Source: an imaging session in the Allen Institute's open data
# After the mouse stops to drink, many superficial inhibitory cells in visual cortex are slow to come back

In this mouse, running switched on nearly nine in ten of the inhibitory neurons imaged in primary visual cortex, but not all at the same pace. After earning a drop of water, the mouse drank and then usually ran off faster than before, yet a large group of inhibitory cells near the cortical surface stayed at about half their earlier activity. They were still recovering six seconds later, while their neighbours recovered as soon as the legs moved. Part of this lag also followed halts without water, but it was deepest after a drink.

The same cells stood apart in other ways. They climbed during the blank gaps between pictures, and they were more active in front of an empty grey screen than during the task. Together these traits suggest a sheet of superficial inhibitory cells whose activity builds slowly with movement and falls with familiar pictures and pauses to drink.

## The circuit and the experiment

Cortical inhibition comes from several families of cells. From other work, parvalbumin (PV) cells inhibit the cell bodies of excitatory neurons and somatostatin (SST) cells inhibit their dendrites. VIP cells mainly inhibit SST cells, which inhibit them in return. Layer 1, just under the surface, has its own inhibitory cells, many marked by the gene Ndnf, which act on the tips of dendrites.

Here all these families carried the calcium indicator jGCaMP8s, so they were seen together but could not be told apart. Eight stacked planes, 40 to 302 µm deep and 400 µm wide, were imaged about eleven times a second. They held 477 usable cell bodies, not counting probable second views of the same cell. Activity is given as ΔF/F, the percentage rise of fluorescence above baseline, and differences in it as points.

The mouse, a four-month-old female, was at the last stage of training on a change-detection task. One of eight familiar photographs flashed for 250 ms, followed by 500 ms of grey, over and over. A lick when the picture changed earned water. No flashes were omitted. The task lasted an hour, with five minutes of grey screen on either side.

For 45 minutes the mouse caught 84% of changes and licked at 8% of repeats. In the last 15 minutes it caught only 23%. All measurements below come from this one session.

## 1. Inhibitory cells take turns across the flash cycle

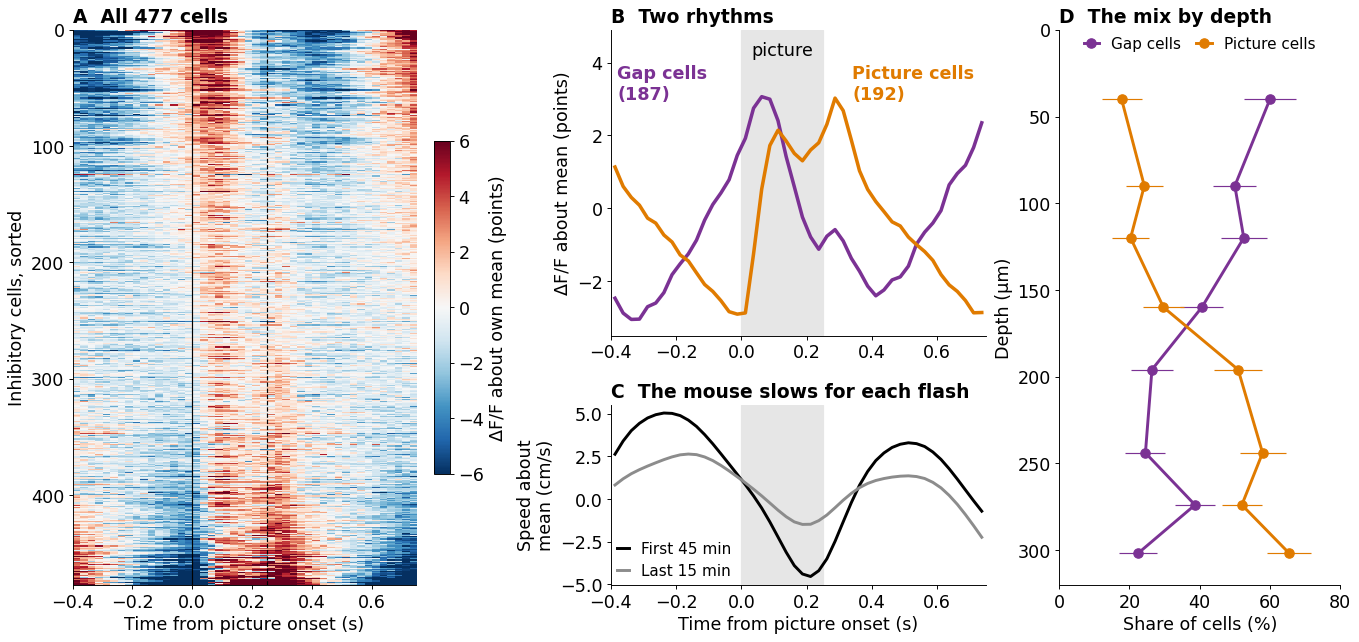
Of the 477 cells, 187 (39%) grew steadily brighter during the grey gap. Call them gap cells. They began to climb about 330 ms before the next picture, peaked 70 ms after it appeared, and then dropped. In 134 of them, activity at the end of the picture was reliably lower than at its start.

Another 192 cells (40%), the picture cells, did the reverse. They jumped within 100 ms of picture onset, peaked again at about 290 ms and decayed through the gap. Both groups swung by about 6 points per cycle (panels A and B). The remaining 98 cells followed the flashes weakly.

The two names mark the ends of a continuum, but each cell kept its place on it. The size of a cell's climb was nearly identical in alternate minutes (correlation 0.97), and with scrambled flash times only two cells appeared to ramp. The climb belonged to the cell bodies themselves, since the surrounding mesh of fibres stayed flat during the gap.

VIP cells are known to ramp between familiar pictures in this task and to be suppressed when the picture arrives (Garrett and colleagues, 2020, PMC7043888). Many gap cells are therefore probably VIP cells, and the picture cells are probably mostly PV and SST cells. A plausible mechanism is that each picture recruits the picture cells, which inhibit the gap cells until the picture is gone.

## 2. Gap cells form a superficial sheet

The mix reversed with depth (panel D). Gap cells made up 60% of the cells at 40 µm and 22% at 302 µm, while picture cells rose from 18% to 66%. The crossover lay between 160 and 196 µm. The trend was not perfectly smooth, as gap cells reached 39% again at 274 µm.

Gap cells in the top 200 µm also fluctuated together. Beyond what pictures and running explained, pairs of them in different planes correlated at 0.27. Pairs of deeper gap cells reached only 0.15, as did pairs with one shallow and one deep member. Pairs of picture cells reached 0.14.

Sideways distance mattered little. Gap cells at similar depths correlated at 0.27 when 20 to 75 µm apart and at 0.23 when more than 200 µm apart. A cell's nearest neighbour belonged to its own group 46% of the time, against 40% by chance, so the groups were largely intermingled.

A wide, flat pattern like this would follow if the shallow cells shared an input that spreads horizontally, such as feedback or neuromodulatory axons in layer 1. That is a guess. The abundance of gap cells at 40 µm also hints that ramping extends beyond VIP cells. Most layer 1 inhibitory cells in auditory cortex are Ndnf cells, and SST cells tightly control their sensory responses (Abs and colleagues, 2018, PMC6226614), so the same mechanism could make them ramp.

One result speaks against a simple seesaw between the groups. From one flash to the next, gap cells and picture cells were positively correlated (0.13). They alternated within a cycle, but over longer times they rose and fell together.

## 3. Running powers both groups, and the running itself keeps time

In the last 15 minutes the mouse alternated between running and standing. Running raised activity in 421 cells (88%) and lowered it in only 7. Gap cells averaged 32% ΔF/F during running and 2% at rest, and picture cells 23% and 4%. The mouse had largely stopped responding by then, but running also brightened 90% of cells before the task began. Movement thus shifted these cells several times more than a flash did. This agrees with the report that locomotion activates VIP, SST and PV cells alike during visual stimulation (Pakan and colleagues, 2016, PMC5030095). The probable source is an arousal signal that accompanies running.

The mouse had also fitted its running to the display (panel C). It began to slow about 220 ms before each picture, was slowest 200 ms after onset, and then sped up again. The swing was 8.7 cm/s around a mean of 29 cm/s. Cells this sensitive to running might ramp merely because the legs do.

That is part of the story. In the quarter second before a picture, gap cells climbed 5.5 points on cycles with the strongest speed swing and 2.5 points on running cycles without the usual swing. But they still climbed 1.5 points when the mouse stood completely still. And when performance collapsed in the last 15 minutes, the speed swing halved to 4.6 cm/s while the climb during running stayed at 4.0 points. The flash cycle appears to set the timing of the ramp, and movement much of its size.

## 4. Stopping to drink leaves a lull that outlasts the drink

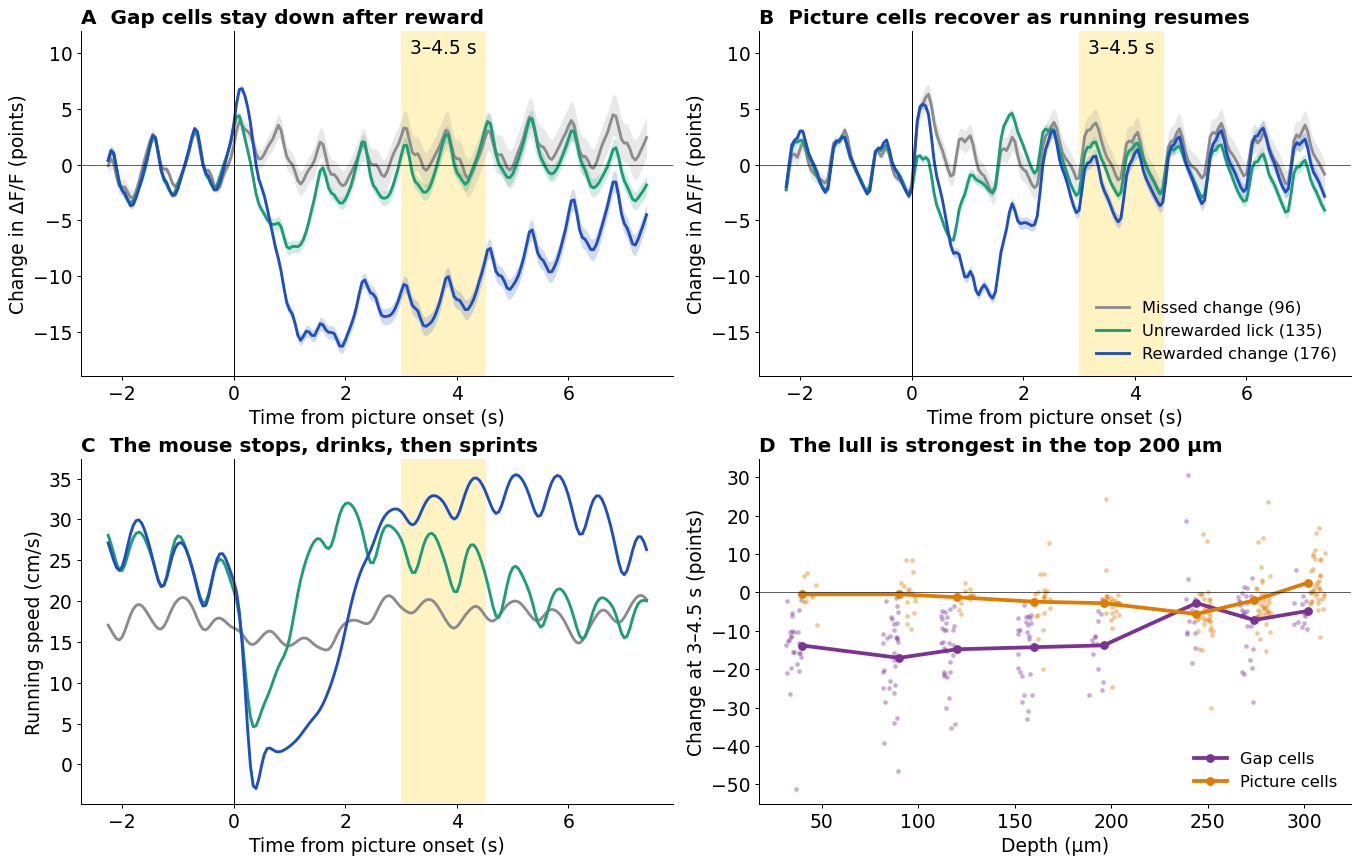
On the 176 rewarded changes, the mouse stopped, made its first lick at about 0.47 s and finished drinking by about 1.8 s. During the drink, 436 cells dimmed and only 5 brightened, much as stopping alone would predict.

Then the groups parted. Between 3 and 4.5 s after the change, the mouse was running at 32 cm/s, up from 24 cm/s beforehand. Picture cells were back to within about 2 points of their earlier level. Gap cells were still 12.1 ± 0.8 points down (mean and standard error across trials), at 12% ΔF/F instead of 24%. The lull was reliable in 162 of the 187 gap cells and appeared on 89% of rewarded trials. About half of it remained at six seconds.

The lull followed the anatomy of the sheet. It measured 15.0 points in gap cells in the top 200 µm and 5.5 points in deeper ones. Across all cells, those with steeper ramps had deeper lulls (rank correlation 0.62). Picture cells in the same shallow planes fell by only 2 to 3 points, which argues against a shift of the tissue as the cause.

Neither a change of picture nor a brief lick was enough. Gap cells moved by +0.9 ± 1.6 points after missed changes and by −0.1 ± 0.7 points after unrewarded licks.

Part of the explanation is that shallow gap cells are slow starters even without water. In 18 sustained runs from rest, far from any reward, picture cells reached their full level within a second. Shallow gap cells were then at 15% ΔF/F and took until four seconds to reach 30%. The cells that built up most over those seconds also had the deepest lulls (rank correlation 0.66).

Stopping was not the whole cause. After 48 unrewarded stops of the same length, about 1.5 s, the deficit was only 2.9 points, against 11.0 for rewarded stops. A stricter estimate, allowing for the picture on screen and the previous six seconds of movement, leaves 5.1 ± 0.5 points unexplained. Between about 40% and 75% of the lull therefore came with drinking, but it need not signal reward. A drink took about eleven licks and a typical unrewarded attempt one or two, and allowing for the number of licks as well leaves only 2 to 4 points.

Other work would have predicted a rise. In mice learning an auditory task, reward activated 83% of responsive VIP cells across the dorsal cortex, including visual cortex (Szadai and colleagues, 2022, PMC9683790). The VIP-like cells here showed no lasting activation, although a brief one could have been hidden by the abrupt stop. Rewards that a practised animal fully expects may act differently from rewards during learning.

One guess at the mechanism is that shallow gap cells follow a slow arousal input, which drains while the mouse stands and drinks and takes seconds to rebuild. The lull did not mark a pause in responding: the mouse began licking on roughly 9% of flashes both during and after it. Without a measure of pupil size, the arousal account remains untested.

## 5. Each picture sets its own sustained level of activity

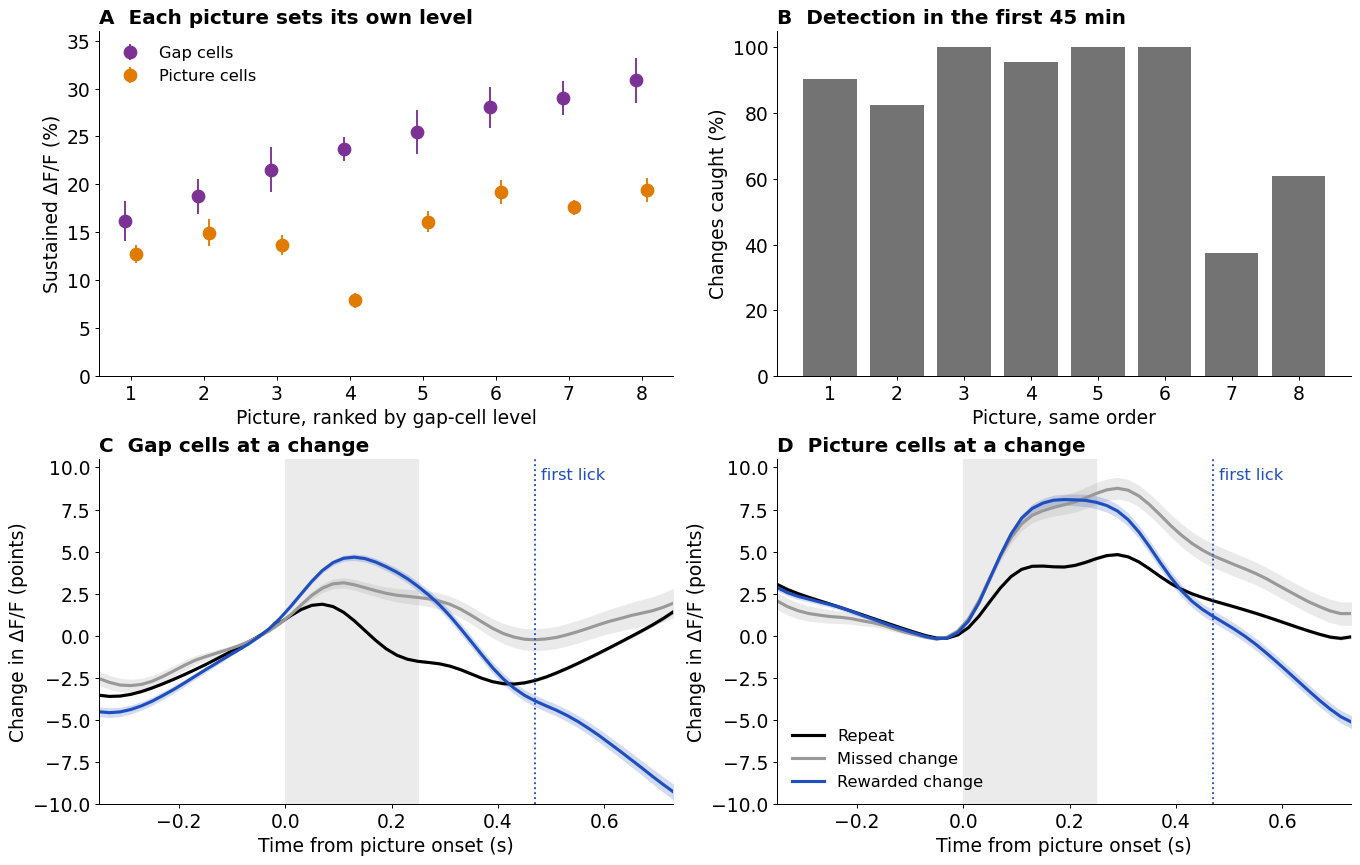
Although pictures interrupted them, gap cells were far from indifferent to which picture it was. During running, and well clear of any reward, their average level ranged from 16% ΔF/F under one photograph to 31% under another (panel A). Running speed was similar for all eight, at 25 to 28 cm/s. The pattern recurred in both halves of the hour (correlation 0.76).

Picture cells ranged from 8% to 19% and mostly favoured the same photographs. The exception was one photograph that left picture cells at their lowest while gap cells sat mid-range. The choice of picture thus changed both the overall activity of inhibitory cells and its balance between the groups.

These differences lasted through the blanks. In the last 150 ms of grey, the pattern across gap cells identified the preceding picture on 94% of held-out flashes, where chance is 12.5%. This need not be a memory, because calcium signals outlast spikes. The simplest mechanism is that inhibitory cells pool the local excitatory activity, which depends on what each photograph places in this patch of the visual field.

The two photographs that held gap cells highest were also the two the mouse found hardest (panel B). In the first 45 minutes it caught 23 of 47 changes to them, against 134 of 141 changes to the other six. This is only a hint. The third-ranked photograph was never missed in that period, and across all eight the relation was not significant.

## 6. A change of picture excites both groups, even when the mouse misses it

A change raised the response in 240 cells and lowered it in 21, compared with repeats of the same photograph. In the first 300 ms, picture cells rose 7.9 points instead of 4.5. Gap cells, which showed no net rise for a repeat, rose 3.7 points (panels C and D). For one flash the two groups stopped taking turns and were active together.

Adaptation was almost complete after a single showing. On missed changes, where no stop or drink intervened, the extra response was gone by the next flash. Long runs took off only a little more: picture cells lost about 13% of their response between the first few repeats and runs of twenty or more. A probable mechanism is that the excitatory inputs serving one picture adapt quickly, so a different picture arrives through fresh ones.

The size of the extra response said little about whether the mouse would lick. In picture cells it was 3.4 points on caught changes and 3.2 on missed ones. In gap cells it was 4.3 points on caught changes and 3.7 on misses in the first 45 minutes, falling to 2.2 on the late misses, when the mouse also ran less.

The population pattern separated a change from a repeat with a score of 0.97 on caught trials, where 0.5 is chance and 1 is perfect. It scored 0.92 on early misses and 0.82 on late ones. Most missed changes had therefore registered in this circuit, and the failure probably lay further on.

## 7. Gap cells are more active on a grey screen than during the task

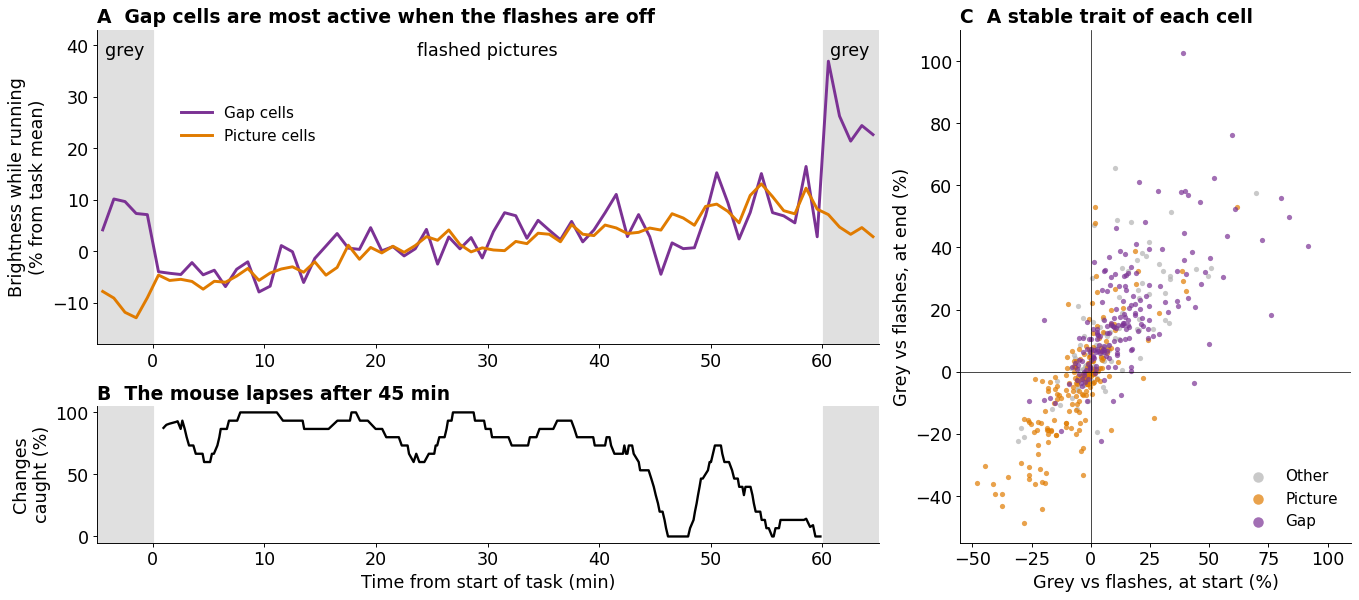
Does the ramp anticipate the next picture, or is it recovery from the last one? The grey periods before and after the task bear on this. With the mouse running in both conditions, the median gap cell was 10.6% brighter during the opening grey than in the first five minutes of flashes. It was 14.5% brighter during the closing grey than in the last five minutes. The median picture cell was 2 to 3% dimmer on grey. The lulls after drinking did not account for the difference, although the grey periods lacked the task as well as the pictures.

A cell's preference for grey was stable across the hour (rank correlation 0.82, panel C), and cells with steeper ramps preferred grey more (0.57). Gap cells stayed high for minutes when no picture was coming. The simplest reading is that each ramp is the start of a return to a high resting level, cut short by the next flash. Spike recordings in this task point the same way: visual cortical neurons ramp straight through an omitted picture without marking its expected time (Nitzan and Buzsáki, 2025, PMC12094227). A contribution from anticipation cannot be excluded here.

The flash responses did not wear out. During running, picture cells responded with 4.7 to 5.0 points in each quarter of the hour. Population patterns from the first quarter still identified the picture on 90% of flashes in the last. Gap cells alone managed 66%, so their picture preferences were less stable than those of picture cells, which managed 90%.

Overall brightness crept up by 13 to 17% over the task in both groups. The rise was largest in the two deepest planes, where the focus shifted by 6 and 9 µm, so it may be partly optical. It cannot explain the preference for grey, which appeared at both ends of the session.

## What this suggests about the circuit

In this trained mouse, inhibitory cells in the upper cortex formed two overlapping populations. The deeper one followed the pictures and tracked running closely. The shallower one was most active when the animal ran with nothing to see. It sank with each familiar picture and took seconds to rebuild after a halt, most of all after a drink.

What the lull does to excitatory neurons depends on which cells carry it. If they are mainly VIP cells, their lull should release SST cells and increase inhibition of dendrites. Picture cells as a group showed no such rebound, although a minority of 25 did rise. If they are mainly layer 1 Ndnf cells, the lull should instead open the dendritic tips to feedback just after a success. Identifying the molecular types of these same cells would help decide between the two.

